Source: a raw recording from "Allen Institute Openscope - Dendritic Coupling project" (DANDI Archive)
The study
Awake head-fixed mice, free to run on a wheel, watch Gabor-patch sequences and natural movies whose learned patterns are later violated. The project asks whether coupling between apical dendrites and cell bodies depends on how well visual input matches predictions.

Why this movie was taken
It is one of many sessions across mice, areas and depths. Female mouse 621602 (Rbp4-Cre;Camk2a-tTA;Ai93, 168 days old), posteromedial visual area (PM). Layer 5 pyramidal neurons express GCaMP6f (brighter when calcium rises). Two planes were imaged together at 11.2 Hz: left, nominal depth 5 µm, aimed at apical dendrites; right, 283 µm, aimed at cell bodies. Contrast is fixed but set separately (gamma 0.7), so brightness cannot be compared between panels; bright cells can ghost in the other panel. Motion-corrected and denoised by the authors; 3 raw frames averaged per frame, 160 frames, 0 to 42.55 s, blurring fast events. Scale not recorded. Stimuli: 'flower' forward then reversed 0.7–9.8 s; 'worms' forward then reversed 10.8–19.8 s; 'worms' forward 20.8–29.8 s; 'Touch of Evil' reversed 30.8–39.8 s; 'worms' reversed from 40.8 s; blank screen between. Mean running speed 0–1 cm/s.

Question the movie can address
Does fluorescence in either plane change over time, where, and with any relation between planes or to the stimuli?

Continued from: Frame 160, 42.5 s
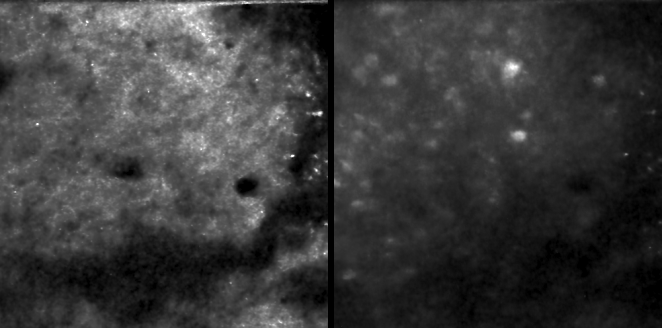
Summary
Layer 5 pyramidal neurons receive input at deep cell bodies and at apical tufts near the surface, and calcium entering either compartment brightens GCaMP6f. Across 42.5 s the deep neurons fired sparsely and mostly in turn. Many somata rose within a few hundred milliseconds and faded over about a second, as expected of short spike bursts. Others stayed active longer: one touching cell stayed bright from about 14 to 17.5 s. The initially brightest cell rose five times, near 5.4, 11, 17, 28.4 and 33 s, the third rise lasting into the following blank, then sank almost to background. Two somata were intense together at 22.5 s, and three rose together at 28.1 s before separating.

Beneath these single-cell events, tuft felt and deep neuropil brightened together slightly from about 12 to 16 s and briefly near 22 s. Against this, short tuft branches lit separately, and one long process flared at 20.3–20.6 s and 21.9 s. Firing thinned late in "Touch of Evil" and resumed around its offset.

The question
The movie answers much of this. Fluorescence clearly changes in individual deep somata: the bright set differs at 0.0, 15.3, 22.5, 29.4 and 42.5 s, while one neighbour of the brightest cell stays within a narrow range, so focus drift is an unlikely cause. Tuft changes are smaller and mostly local. One relation between planes is well supported: a tuft cluster, offset from the brightest soma, brightens at all five of its rises. Their correlation is 0.66, higher than at any of 140 time shifts and than with any other soma tested. Weaker matches link a streak to a soma at the lower edge (two of three events) and several branches to the cell that burst at 32.1 s. Crosstalk places ghosts directly above some bright somata, but not these offset branches. Most somatic bursts have no clear tuft counterpart. In V1, nearly all tuft events appear at the soma, while at least 40% of somatic events fade before the distal tuft [PMC6974354]; tufts outside this field would add to that. Some bursts fall near transitions, such as 0.8 and 39.9 s, but none repeats: the two worms presentations recruit different cells at matching times. No prediction effect is shown.

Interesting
The tuft cluster and the brightest cell repeat their pairing five times, yet a curved branch nearby joins clearly only near 11, 18 and 28.4 s, and both fade near 19 s while the soma stays saturated. Spikes may invade the tuft variably, or local input may gate it. Confidence in the pairing is fairly high, and low on mechanism; a z-stack tracing the trunk and faster unsaturated imaging would decide.

The long tuft process, a short horizontal one and an elongated deep process share both the 20.3–20.6 and 21.9 s peaks. They could be parts of one cell or receive common drive. Confidence is moderate that they are related; tracing or sparse labelling would settle how.

The slow joint brightening of both planes began about 3 s before the movie's midpoint and peaked near 16 s, with running at or below 1 cm/s. Arousal, summed weak activity or a small depth shift could cause it. Confidence is low; pupil size and repeats across the session would test it.

The steady neighbour stays bright without a large transient while the cell beside it varies widely. It may be silent with strong expression, be firing tonically, or have impaired calcium handling. I am confident of its steadiness but not its cause; longer recordings, a nuclear-exclusion check and targeted electrophysiology could separate these.

